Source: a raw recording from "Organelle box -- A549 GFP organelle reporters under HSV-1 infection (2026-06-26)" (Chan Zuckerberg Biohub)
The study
Live A549 human lung adenocarcinoma cells, each well carrying one GFP-tagged organelle marker, are left uninfected or given mCherry-tagged herpes simplex virus 1 (HSV-1) at MOI 3, and imaged by spinning-disk confocal.

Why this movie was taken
It is one of 32 infected fields (wells B2, C2) filmed with this marker, beside 9 uninfected fields (well A2), as part of a survey of organelles during infection. Nobody chose it for what it shows. Four panels of one field: top left, GFP-tagged H2BC21 (chromatin marker), maximum projection that may not span the cells' whole depth; top right, label-free phase, one plane; bottom left, viral mCherry, which fills infected cells, one plane; bottom right, Hoechst (DNA), one plane. There are 7 frames, at 0, 3, 6, 9, 12, 15 and 18 h after virus was added; 0.352 µm per pixel. Fluorescence is shown at gamma 0.7 with fixed contrast; the brightest parts can saturate. No correction for bleaching, drift or focus. Cells can move, divide or detach unseen between frames, and fields of one well may overlap.

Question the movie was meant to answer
Do the chromatin marker, DNA stain, viral signal and cell shape change over 18 h after virus is added, and if so when and in which cells?

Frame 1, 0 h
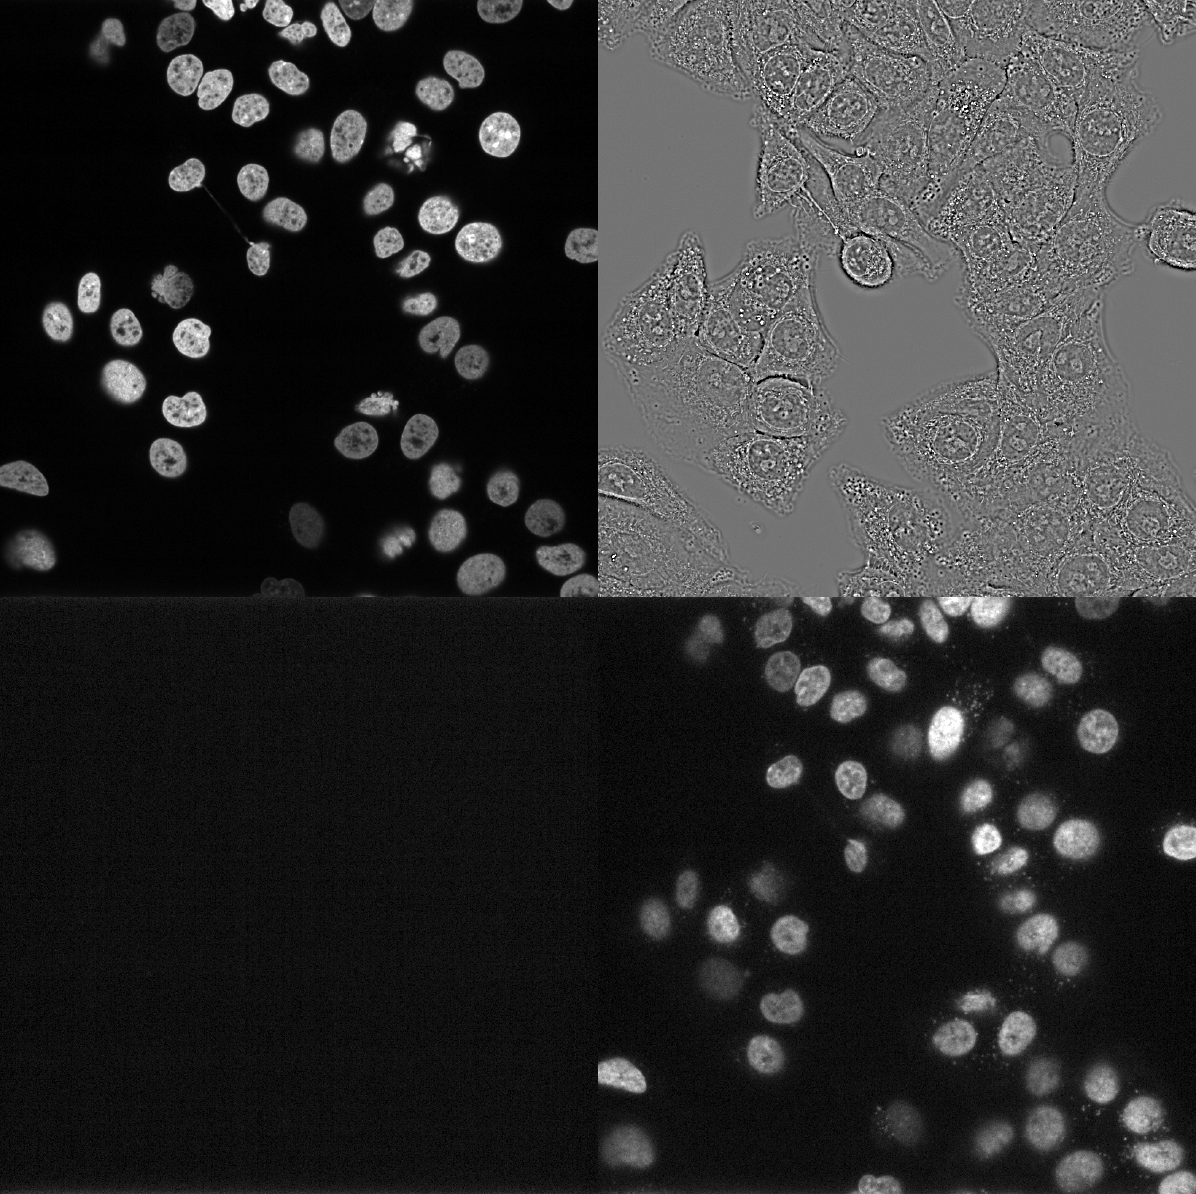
These A549 cells are epithelial-like lung cancer cells. Their DNA is wrapped around histones, and GFP-tagged H2BC21, a core histone, reports where that chromatin sits, while Hoechst reports the DNA itself. HSV-1 delivers its genome into the nucleus, where viral genes are transcribed, DNA is replicated and capsids assemble. In other work, the growing replication compartments push host chromatin toward the nuclear rim, and infected cells later round up. The experiment asks whether and when that happens here, with mCherry reporting viral gene expression.

At 0 h the culture shows no sign of infection: mCherry is at background everywhere, as expected before viral proteins have been made. Most cells are flat and spread in cohesive islands, with open substrate still free between them. H2B fills most nuclei with a fine, mottled texture, interrupted by dark holes that match nucleoli visible in phase, and Hoechst largely agrees.

The baseline is not uniform. A thin H2B strand joins two nuclei, one in a rounded cell, probably a chromatin bridge left by faulty chromosome separation. Several other nuclei are lobed or fragmented, with one broken into bright clumps. Such defects, probably reflecting this cancer line's unstable genome or some dying cells, predate any viral effect and should not later be credited to HSV-1.

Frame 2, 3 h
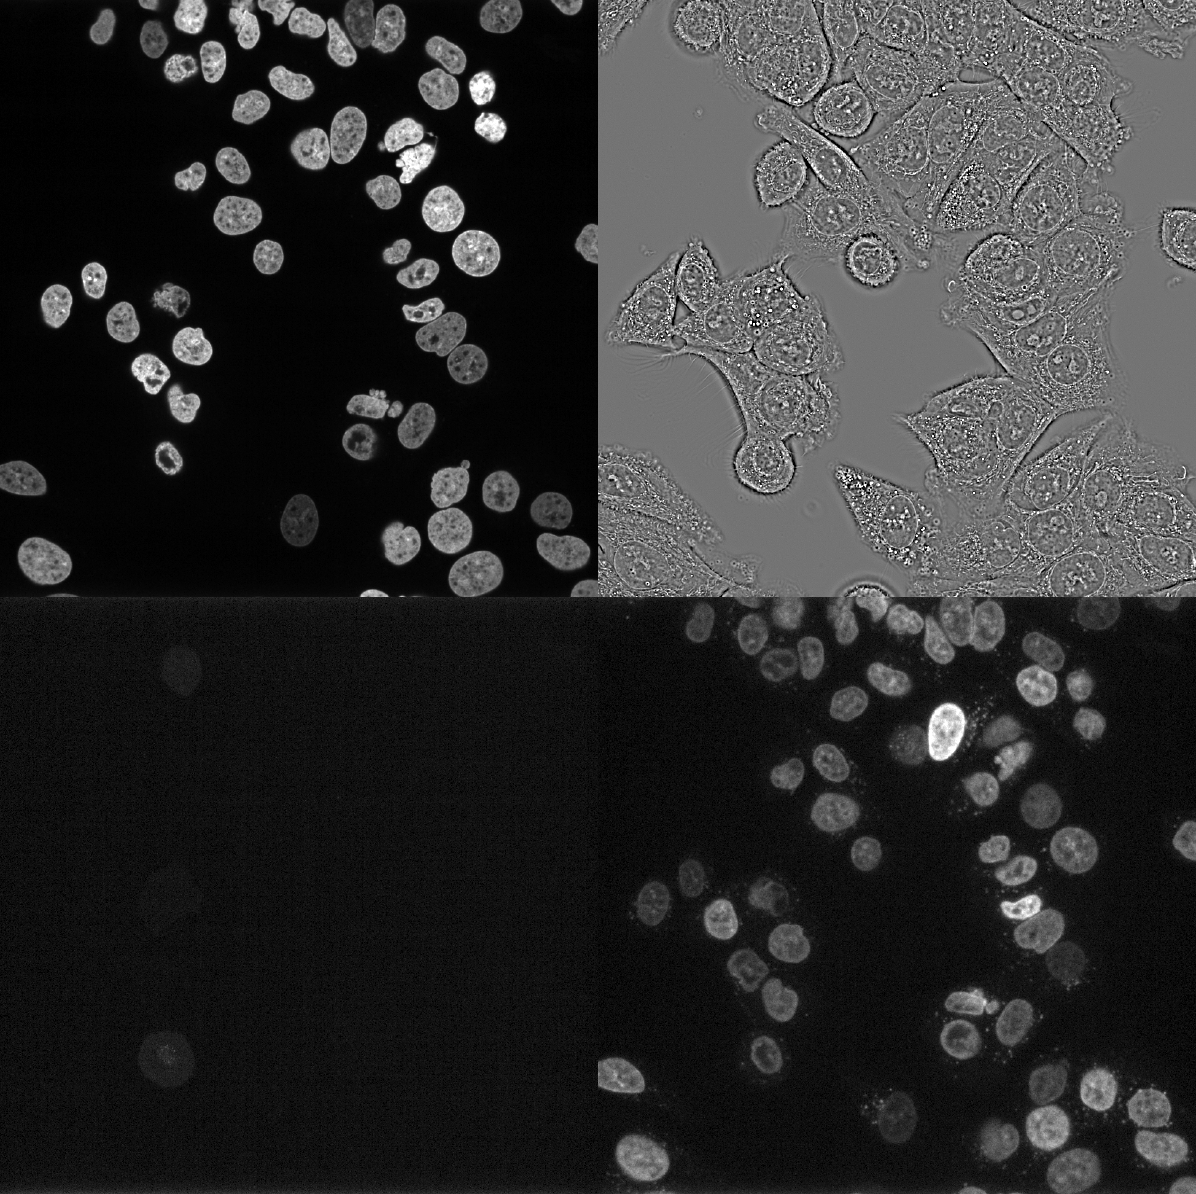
Viral gene expression has begun in a few cells, and the clearest responder is already reorganising its nucleus. mCherry rises faintly in three cells. The strongest, at the lower tip of the left island, was flat at 0 h and is now rounded, attached to its neighbours by a narrow neck. Its nucleus has shrunk, H2B and Hoechst both form a rim around a dark centre, and its faint mCherry is speckled and strongest inside that centre, so viral protein is gathering in the nucleus from the start. Replication compartments may be displacing chromatin there, though neither channel shows viral DNA. A second mCherry-positive cell, near the top, also has a partly hollowed nucleus; the third already had a fragmented nucleus at 0 h.

Large H2B-poor areas also appear in a few cells without visible mCherry. These may be infections not yet bright enough to detect, or enlarged nucleoli.

Elsewhere, most nuclei keep their mottled chromatin. The chromatin strand is no longer visible, and one bright nucleus seems to have been replaced by two compact ones, probably daughters of a division. The left island has partly retracted, mostly in cells without detectable mCherry. Two uninfected fields spread over the same 3 h, so retraction probably reflects exposure to virus, although the reporter cannot yet assign it to infected cells.

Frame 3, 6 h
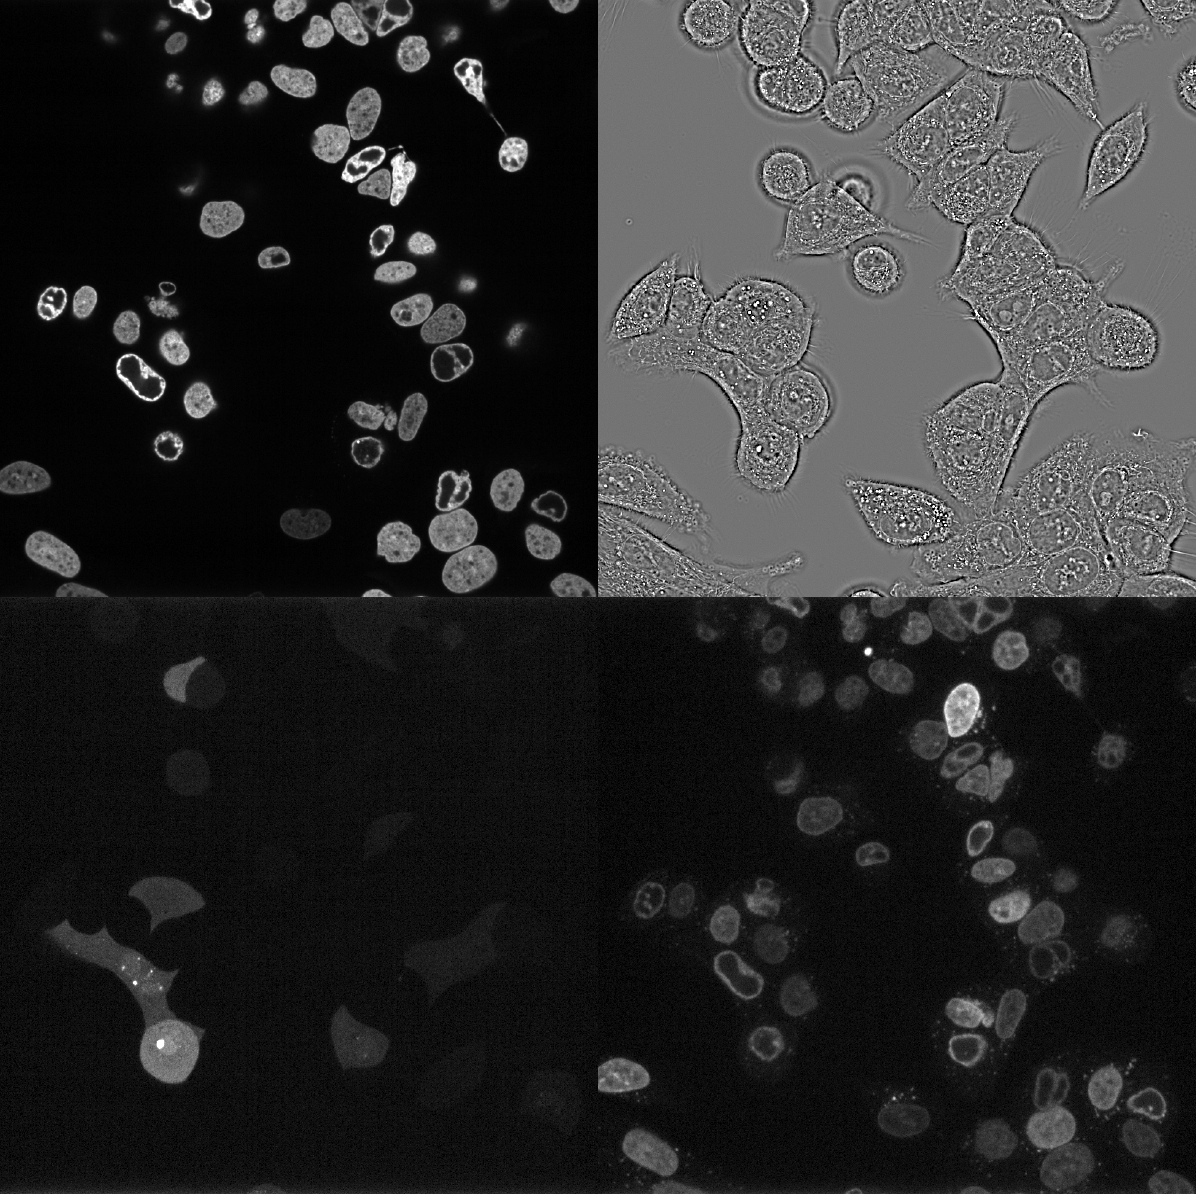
Host chromatin is now being pushed to the nuclear edge in many cells, as expected if viral replication compartments are growing inside. H2B in roughly a dozen nuclei has gone from mottled to a bright rim around a dark interior. Hoechst forms matching rims, so host DNA has moved along with the histone. Two nuclei with large H2B-poor areas but no clear mCherry at 3 h are now fully hollow in mCherry-positive cells, favouring early infection over enlarged nucleoli. One of them, in the left island, has also swollen, from about 140 to 200 µm² in outline.

Viral expression has spread from three cells to about 15. mCherry is strongest in the rounded cell at the left island's tip, which holds a bright focus inside its nucleus. The swollen nucleus above it also holds several mCherry foci, and its mCherry already exceeds that of the cytoplasm. These may be sites of viral protein or capsid accumulation, though the tagged protein is unknown. A few hollow nuclei, including one of the two probable daughters seen at 3 h, have mCherry barely above background, so chromatin displacement can apparently precede a clear reporter signal. Hollowing doesn't require rounding: some affected cells remain spread.

An H2B strand links the two daughters, suggesting incomplete chromosome separation. Islands retract further, including cells without mCherry, while uninfected fields keep spreading.

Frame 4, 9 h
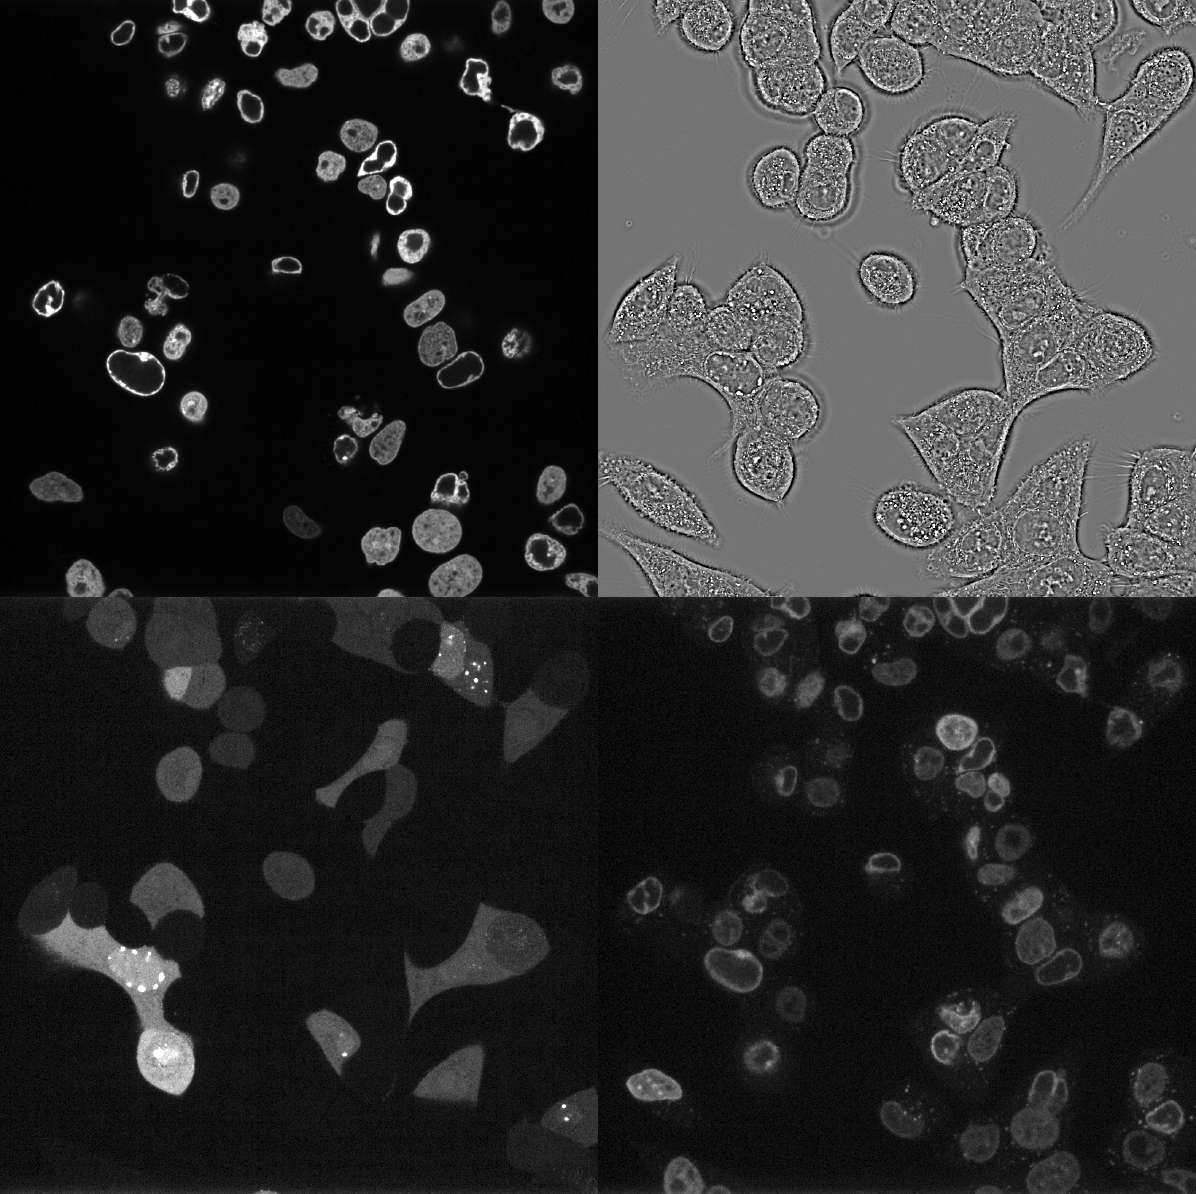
Infection has shifted from scattered cells to much of the field, with mCherry now detectable in roughly 30 cells and brighter in those already positive, and rims now outline nearly half the nuclei. The lone central cell and the left island's outer cell, whose nuclei were already hollow at 6 h with barely a trace of mCherry, are now clearly positive. In them chromatin moved while the reporter was only beginning to rise.

Viral protein keeps concentrating inside nuclei. In the left island, the hollow nucleus has swollen further, to over 300 µm², thinning its H2B rim. Its mCherry foci have grown and now line the edge; matching granules in phase indicate dense bodies. Similar foci appear in other cells, including several nuclei near the top, and are probably sites of viral protein or capsid accumulation.

Both nuclei of the bridged pair are now hollow, and only a short piece of their H2B strand remains visible. Several lower-right cells still have mottled chromatin and no evident mCherry. Retraction continues, and the spread cell above the left island has rounded without clear mCherry.

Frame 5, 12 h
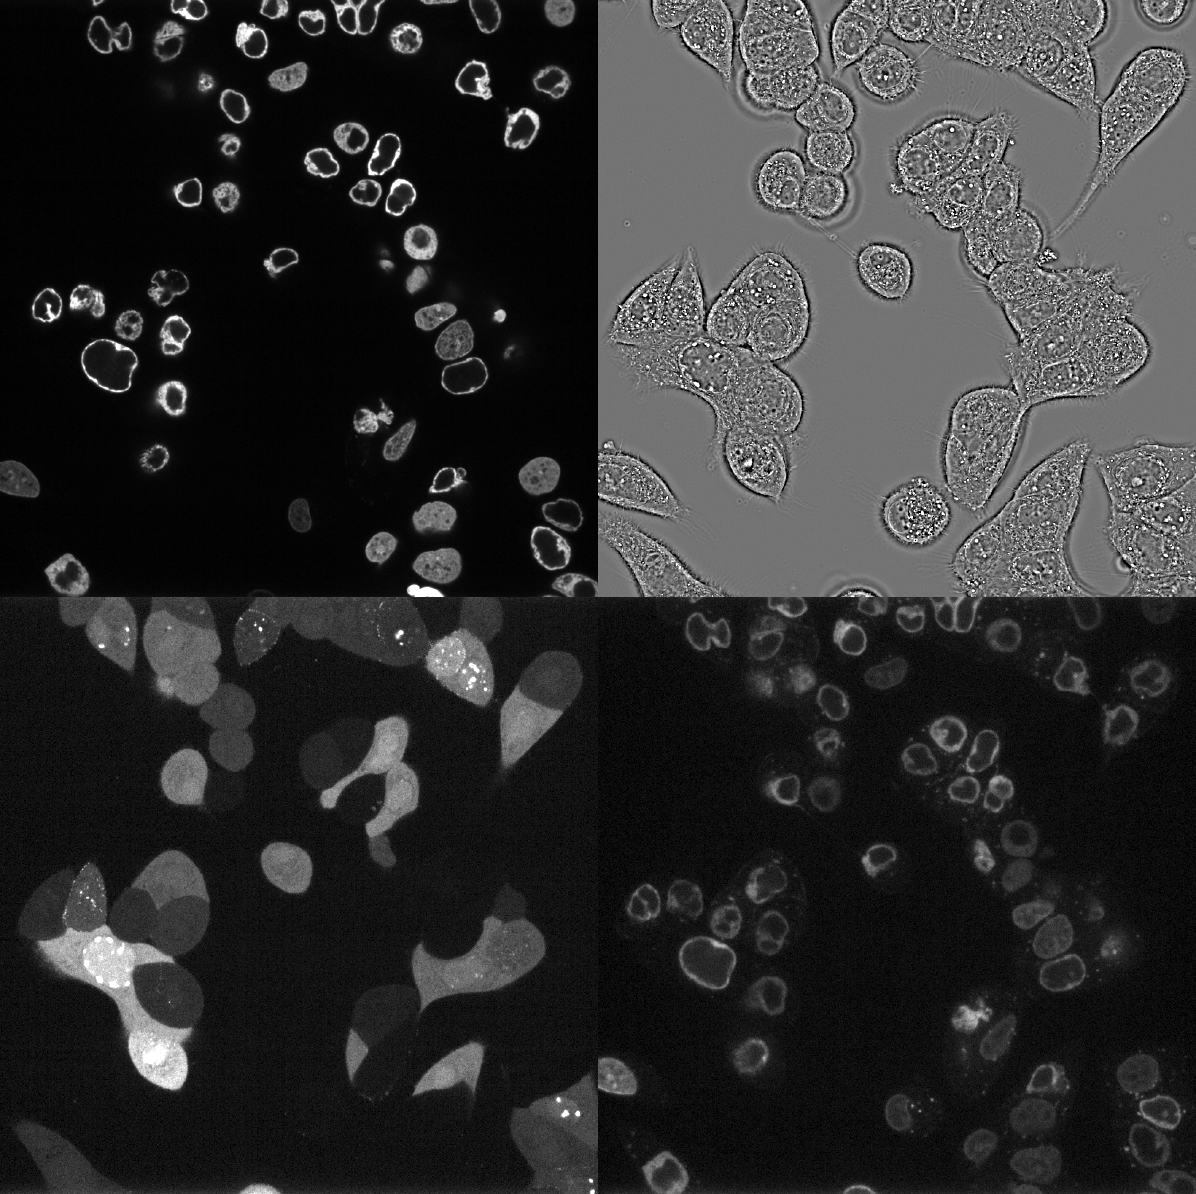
A second set of cells is now turning its nuclei over to infection, while earlier ones accumulate more viral protein. In the upper-right cluster, three nuclei that were mottled at 9 h now have H2B and Hoechst rims around cleared areas, and their cells, dark at 9 h, now carry faint mCherry. Chromatin clearing and reporter therefore appeared within the same 3 h here, and their order is not resolved. The left island's lower-right cell, dark in mCherry at 9 h, is likewise now weakly positive with a hollowing nucleus. At MOI 3 these could be slow first-round infections; spread from neighbours is also possible, and the movie cannot separate them.

In the left island's swollen nucleus, mCherry brightens further, still above the cytoplasmic signal, and its peripheral foci persist. In a cell above it and another at the top, puncta also line the cell edge, perhaps viral protein or particles reaching the surface.

Several lower-right nuclei remain mottled. One nearby cell has rounded with no chromatin rim and no clear mCherry, so rounding can occur without visible signs of viral takeover in that cell.

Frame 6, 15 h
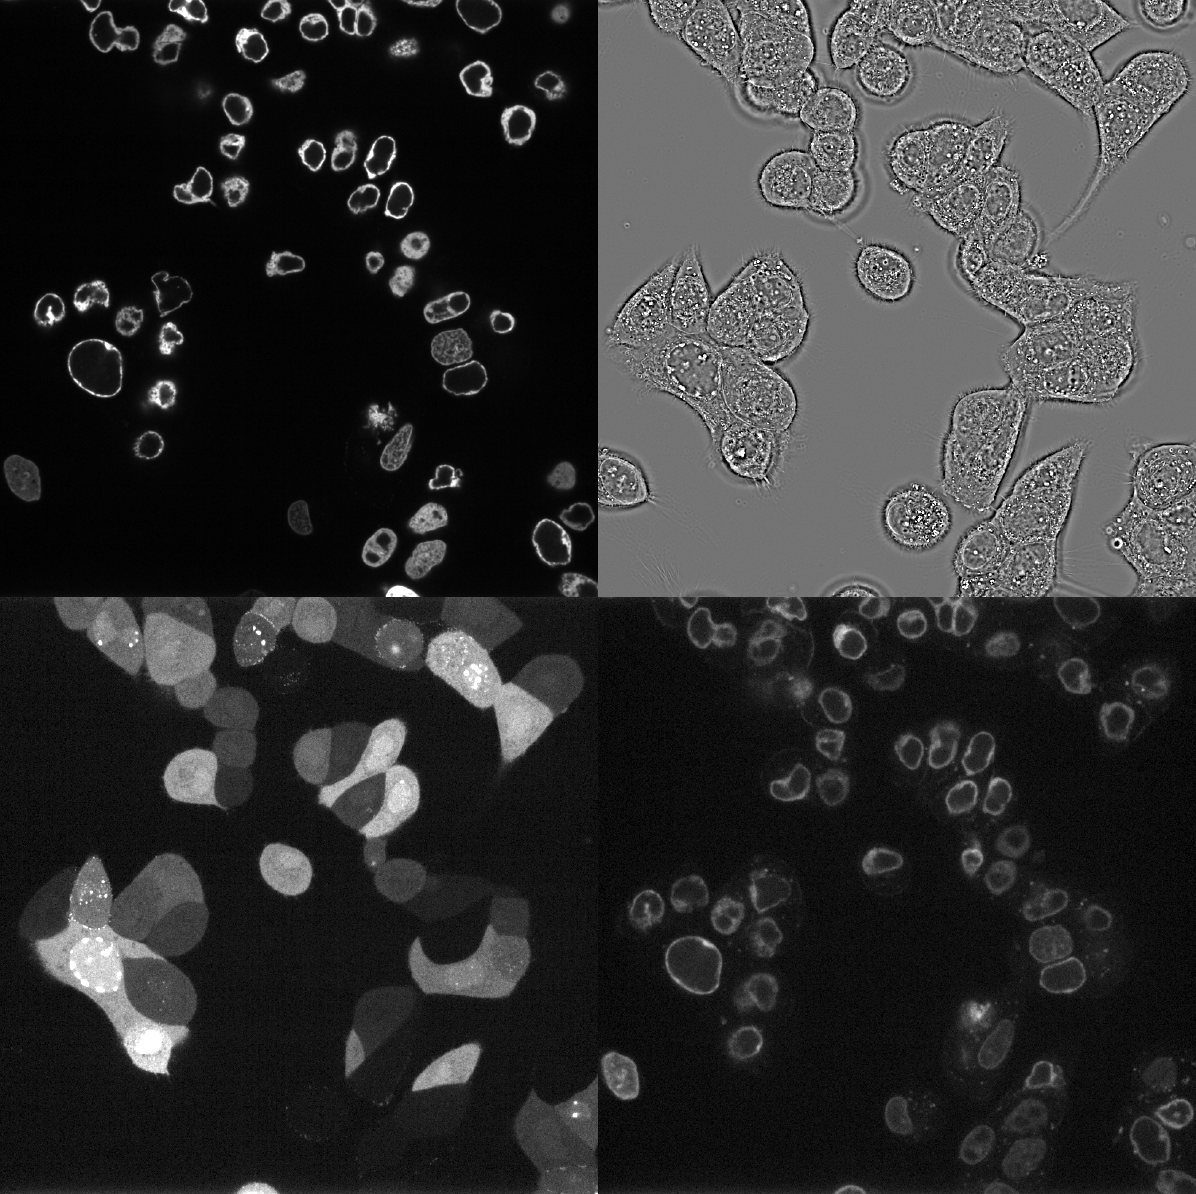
The second set of infected cells is now making much more viral protein. In the upper-right cluster, the cells that were faint at 12 h now show clear mCherry, and their nuclei stay hollow. Nuclei farther along this chain and in the lower-right group are at an earlier stage: two that were mottled now have cleared areas separated by a chromatin bar, perhaps because several replication compartments grow separately before merging. Both cells already carry faint mCherry. A lower-right neighbour is also faintly positive while its nucleus is still mottled, so here the reporter is visible before any clear rim; the order of the two signs differs between cells.

The left island's swollen nucleus has become rounder, and its peripheral mCherry foci have enlarged, so viral protein is still accumulating there. Its upper neighbour now has more puncta along its edge. Near the top, a round cell with only a trace of diffuse mCherry carries faint puncta, and the lone rounded cell near the lower-right group has puncta along its edge although its chromatin is mottled. These could be particles from neighbours or early viral products, so they don't prove spread.

A few lower-right nuclei stay mottled. The weakly mCherry-positive cell at the lower-left border is gone, having either migrated out or detached. Most infected cells remain attached.

